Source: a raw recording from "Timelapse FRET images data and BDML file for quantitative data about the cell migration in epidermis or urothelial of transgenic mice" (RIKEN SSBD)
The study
The authors use intravital two-photon microscopy to compare cell movement in ear epidermis and bladder urothelium of anaesthetised adult mice expressing the ERK sensor EKAREV. Tissue is unwounded, needle-wounded (skin) or laser-ablated (bladder); some wounded mice received the MEK inhibitor PD0325901.

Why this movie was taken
It is a wounded-skin recording with no drug recorded; others in the collection are wounded skin given the inhibitor. The ear was wounded with a 29-gauge needle about 2 h before imaging (paper protocol), so wounding itself is not filmed. The mouse expresses cytoplasmic EKAREV-NES, so nuclei look dark. Grey is the CFP channel alone, excited at 840 nm; it is not a FRET ratio, and brightness does not report ERK activity. Single panel, 512 x 512 pixels, 0.828 µm per pixel (about 424 µm across); 82 frames, 10 min apart, 0 to 810 min. Each frame is one optical plane, apparently chosen from a z-stack; focus varies, so the layer in view and brightness can change for optical reasons. Frames are not aligned, so whole-field jumps can be animal or stage motion. They are lightly smoothed, with fixed contrast and gamma 0.7. No label in the frames shown marks the wound.

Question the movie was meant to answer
How, if at all, do epidermal cells move during the hours after a needle wound without drug?

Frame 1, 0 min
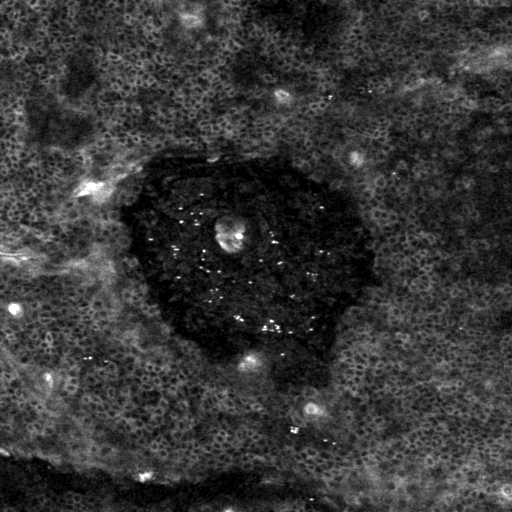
The mouse ear epidermis is a thin, stratified sheet of keratinocytes, pierced by hair follicles and resting on dermis. Basal cells divide and adhere to the basement membrane, while their daughters move up, flatten and form the barrier. After a breach, keratinocytes in other skin wounds loosen their adhesions, polarise and crawl toward the gap as a connected sheet, with proliferation farther back helping to supply cells. ERK signalling, driven by growth-factor receptors such as EGFR, is thought to support this movement. With no drug recorded, this movie asks how the cells move when that pathway has not been deliberately blocked.

About 2 h after wounding, the keratinocytes still form a packed, continuous sheet. EKAREV-NES fills their cytoplasm and leaves nuclei dark, so each appears as a small ring; their size and density suggest a basal or near-basal layer. They stop at an irregular border around a region roughly 200 µm across that lacks recognisable cells, probably the needle wound, though unevenness of the tissue in this plane could contribute. Its bright central body and scattered puncta may be a hair remnant or autofluorescent debris. Brighter round structures among the keratinocytes are probably hair follicles. A single frame cannot show whether the margin has begun to advance.

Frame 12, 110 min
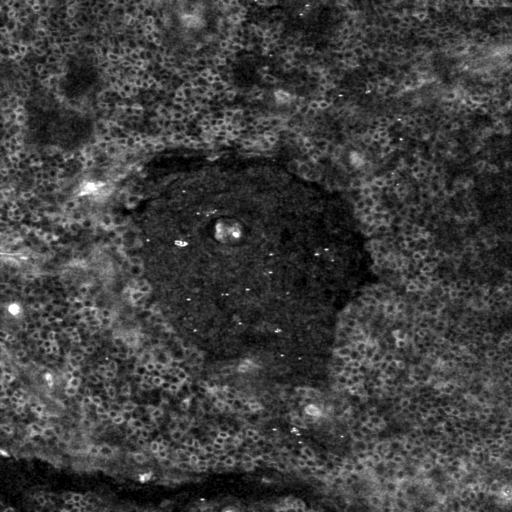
The keratinocyte sheet largely holds its position over these 110 min, roughly 2 to 4 h after wounding. Around most of the gap, the border stays within about a cell width of where it began, and a recognisable cluster of large cells on its left flank stays put beside the hair-like central body. No crawling front is evident. In other skin wounds, keratinocytes need hours to remodel adhesions and become motile, so this could be a lag, but adhesion changes cannot be seen here.

Inside, a faint, fine-grained signal gradually replaces much of the dark rim, especially along the lower left, without resolved cell rings. Exudate or clot could contribute, but a depth change is at least as likely: cells outside now look larger and crisper, and several follicles dim. This filling is therefore not closure. The bright puncta rarely persist in place between frames, which weakens the earlier suggestion of fixed debris.

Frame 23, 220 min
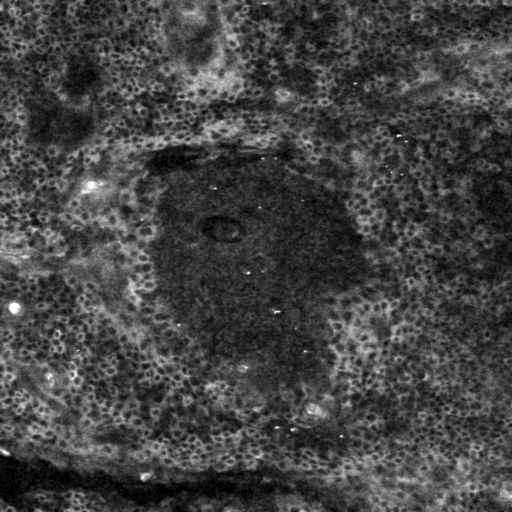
The keratinocytes beside the gap now start to flow toward it, roughly 4 to 6 h after wounding, and the right and lower-right flanks lead. Until about 160 min most cells near the edge drift inward at only 1 to 2 µm per hour. Around 200 min those on the right and lower right reach about 4 µm per hour, while cells above the gap still do not move. Bright structures outside the wound stay in place, so whole-field drift does not explain this.

On the left flank the border appears to shift inward by up to about 10 µm, and the small cleft at the upper left gives way to cells by about 160 min. Cells followed there move only about 3 µm, so part of that gain is probably cells coming into this plane. The central body fades steadily after 160 min, which also points to a depth change.

The cells remain connected rings as they move, as expected of a sheet. This fits a lag ending, probably as edge cells loosen their matrix attachments and pull on neighbours, though neither is visible. In scratch-wounded mouse back skin, basal cells also enter the wound bed only after a delay [PMC7723264].

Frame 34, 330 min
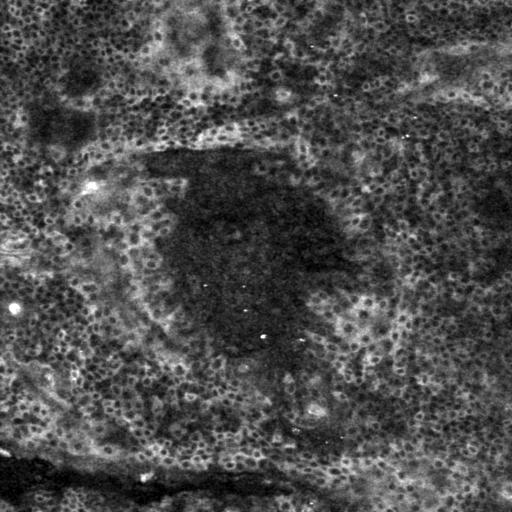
The keratinocytes are now advancing from most sides of the gap, roughly 6 to 7.5 h after wounding, and the flow is strongest from the right. Cells on the right, upper right and lower right move inward at about 6 µm per hour, and those borders gain about 20 µm. The left flank moves at less than half that speed, although its border gains about 10 to 20 µm. From around 290 min, cells also enter at the upper right. Bright landmarks outside the wound stay put and the borders approach from opposite directions, so whole-field drift cannot explain this.

Inward speed falls with distance, to about 2 µm per hour in cells 120 to 160 µm from the gap's centre and under 1 µm per hour farther out. That gradient fits edge cells crawling and pulling on followers while staying in contact. Many near the front also look larger and more loosely packed, so they are probably spreading, though viewing a different layer could contribute.

The upper margin remains straight and nearly fixed while cells from the left extend below it. That edge may be a fold or step that impedes crawling. Its slit fills only with faint haze, and the central body fades unevenly, so depth still limits exact distances.

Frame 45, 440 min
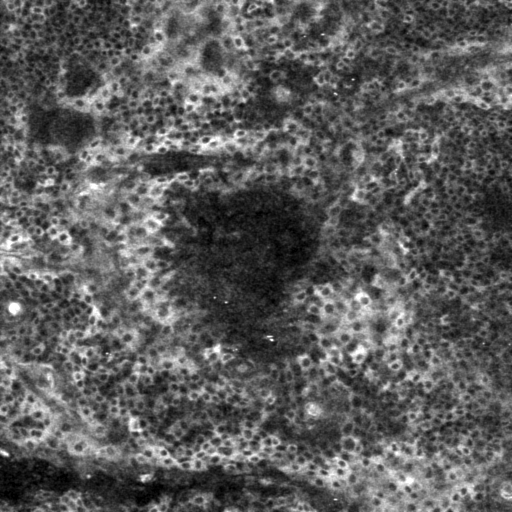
The keratinocytes now close the gap most strongly from above and from the right, about 7.5 to 9.5 h after wounding. A tongue of cells creeps leftward from the upper right from about 350 min, and by about 400 min it joins cells from the left flank. The joined band thickens, cutting the dark slit off from the main gap. The last stretch, some 50 µm, fills in about 30 min. That is fast for crawling alone, so cells probably also came down from the upper margin or rose into this plane.

The right border gains about 20 to 30 µm and the lower-right cluster about 10 µm, while the left flank now barely moves. Landmarks outside hold still. Several lower-right cells stretch toward the gap while staying in contact, which suggests traction-driven collective migration. The upper margin is not the lasting barrier I suggested: cells bypass or cross it, leaving the slit as a pocket.

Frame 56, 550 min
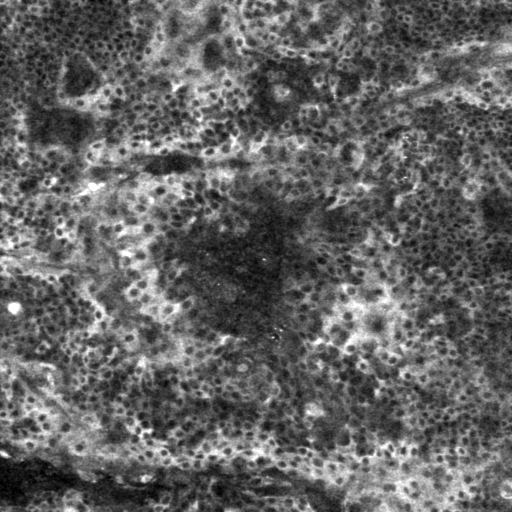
The keratinocytes keep closing the gap as a connected sheet, about 9.5 to 11 h after wounding, now from the right, the lower right and above. The upper and right fronts gain roughly 20 to 25 µm or somewhat more while landmarks outside hold still. That is just over 10 µm per hour, plausible for crawling and slower than the sudden filling near 400 min. Cells just behind follow at about 5 to 7 µm per hour, while the left flank moves at about 1 µm per hour.

From about 500 min, cells below the slit show elongated nuclei slanting toward the gap, and similar narrow cells line the right border. This alignment suggests that traction from the front stretches the sheet, though protrusions are not resolved. The slit persists, so the sheet has gone around it rather than closing it.

At the lower right, smaller, dimmer cells replace the bright, large cells at the edge. The dark centre of the bright cluster moves inward only about 5 µm, while small cells nearer the gap cover roughly three times that. Two layers are therefore probably sliding past each other, though a depth change could contribute, so my earlier reading of that cluster as one advancing front is less secure.

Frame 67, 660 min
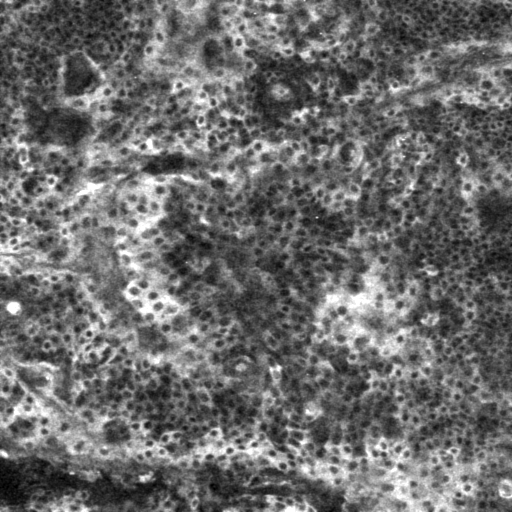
The keratinocytes have nearly closed the gap in this plane, about 11 to 13 h after wounding, leaving a hazy area roughly 50 µm across where cells are not resolved. The right and upper-right fronts do most of the work and gain about 20 to 30 µm. Much of this comes early: the cell-free area falls by roughly 40% between 550 and 600 min and then changes little until about 640 min. Around 620 to 640 min, cells on the right form rows with narrow nuclei pointing into the gap, which supports collective, traction-driven crawling.

The upper front pauses until about 640 min at a hazy patch where the hair-like body stood at the start, so a remnant there may be slowing it. Cells then become visible across much of the left interior within 20 min, too fast for crawling alone, so some probably rose or came into this plane.

On the left flank, the large, bright cells move only about 2 µm per hour behind a sharp border while smaller, dimmer cells appear ahead of them. The small cells in the middle move at about 8 µm per hour. This strengthens the two-layer idea: the closing cells are probably basal, moving past or beneath slower suprabasal cells, as in scratch-wounded back skin [PMC7723264]. My early tracking of bright borders may therefore have underestimated the true advance.

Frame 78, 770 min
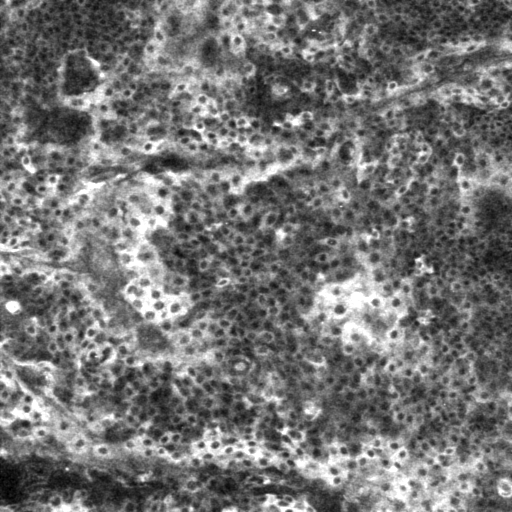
The keratinocytes have now covered the former gap with continuous cells in this plane, about 13 to 15 h after wounding. The last hazy area, some 50 µm from where the hair-like body stood, still lacks clear cells at 680 min, begins to show nuclei by 700 min and is packed with small rings by 720 min. Filling roughly 50 µm this fast exceeds the earlier crawling rate. The fronts had probably nearly met already, with the last cells rising into view. The tissue outside shows no matching jump in appearance, so a large field-wide focus step is unlikely, though a small one remains possible.

Movement subsides gradually. Cells in and around the new cover slow from about 5 µm per hour near 670 min to about 2 by 770 min, and inward-pointing rows become less obvious. The slowing was already under way before the last haze filled. Contact on all sides probably removes the free edge that guides crawling, but falling tension as the gap narrows could start the decline.

The large, bright cells on the left and lower right still stand roughly 100 µm apart, with small cells between them. The left ones are nearly still, while the right ones creep inward at about 3 µm per hour. This supports basal keratinocytes closing first beneath lagging suprabasal cells, although a sloping plane could contribute. Closure here therefore does not show that the layered barrier is restored.

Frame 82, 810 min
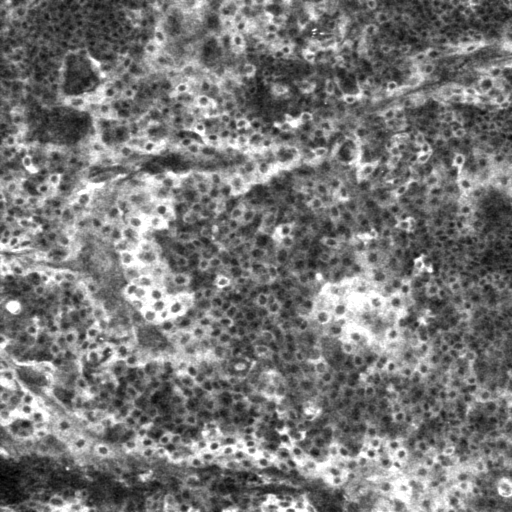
The keratinocytes now hold a continuous cover over the former gap with little net movement, about 15 to 15.5 h after wounding. Most cells within the cover shift by only about 1 to 2 µm in 40 min, and no new opening appears. Cells on the right and lower right still creep inward at about 2 µm per hour, so the flow is fading rather than fully stopped. This supports the idea that migration slows once the fronts meet, probably because contact removes the free edge. Small changes in ring brightness and clarity more likely reflect focus.

The large, bright cells also barely move and remain about 100 µm apart at their closest. The slit persists too. If they are suprabasal, the upper layers have not yet followed the basal sheet.

Overall, the movie supports a lag, then uneven collective inward migration led by the right side, then a gradual slowing around coverage. It cannot show that ERK drove this, which needs the inhibitor comparison, and depth changes limit exact speeds.

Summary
Keratinocytes, the cells of the epidermis, normally form a stationary layered sheet. In other skin wounds, a breach makes edge cells loosen adhesions and crawl while remaining attached to neighbours. Here, about 2 h after wounding, they surround a gap about 200 µm across and largely hold position until roughly 160 min. Around 200 min the right and lower-right flanks begin to flow inward, and by 330 min they and the upper right move at about 6 µm per hour while the left moves at less than half that. By 440 min, cells have bypassed a slit at the upper margin and the gap is roughly 110 to 120 µm across. Narrow nuclei aligned toward the gap (from about 500 min, clearest at 620 to 640 min) suggest collective migration under traction. Small cells cover the gap by about 720 min. Movement falls gradually, from about 7 µm per hour beside the gap near 550 min to about 2 by the end, probably because contact removes the free edge. Clusters of large, bright cells lag on either side, suggesting that basal cells close first. Some sudden filling was too fast for crawling and probably reflects cells rising or coming into the plane.

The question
The movie answers the question partly. After a needle wound without recorded drug, keratinocytes move inward as a connected sheet, unevenly and after a lag, then slow as the gap is covered. Frames at 220, 330, 440 and 660 min show the borders approaching from several sides while outside landmarks hold still; 720 to 810 min shows cover and little movement. The fronts advance at about 10 µm per hour and cells just behind at about 4 to 9 µm per hour, fastest on the right. Exact speeds are insecure because the plane varies, cells could be followed for only part of the movie, and no label confirms that the gap is the wound. The grey signal says nothing about ERK activity. In three companion recordings with the MEK inhibitor, cell-free areas remain in view at the end (480, 710 and 980 min) and cells beside them mostly move inward at no more than about 2.5 µm per hour. That fits a role for ERK in migration, but wound shape, depth and injection time differ, so it is not proof.

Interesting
1. Large, bright cells stay about 100 µm apart while small cells cover the space between them (660, 810 min). From 440 to 660 min the small cells move at about 8 µm per hour and the large left ones at about 2 to 3. Basal cells may close beneath lagging suprabasal cells, as in scratch-wounded back skin [PMC7723264], although that paper notes that both layers migrated in full-thickness ear wounds. I am moderately sure, since a sloping plane could mimic this. Full z-stacks with keratin 14 and keratin 10 markers, plus a barrier dye, would test it.

2. The sheet goes around the slit at the upper margin, leaving it as a pocket (440 to 810 min). A fold or missing matrix may block crawling while neighbours bridge it. The persistence is clear, the cause a guess. Second-harmonic imaging of collagen and basement-membrane staining would show what lies there.

3. The upper front pauses from about 550 to 640 min at the place where a hair-like body stood at 0 min, while other fronts move on. A hair remnant or debris may obstruct crawling there. The coincidence in place is clear, but the cause is a guess, because the body faded from this plane early. Depth-resolved imaging of the body and the cells meeting it would decide.

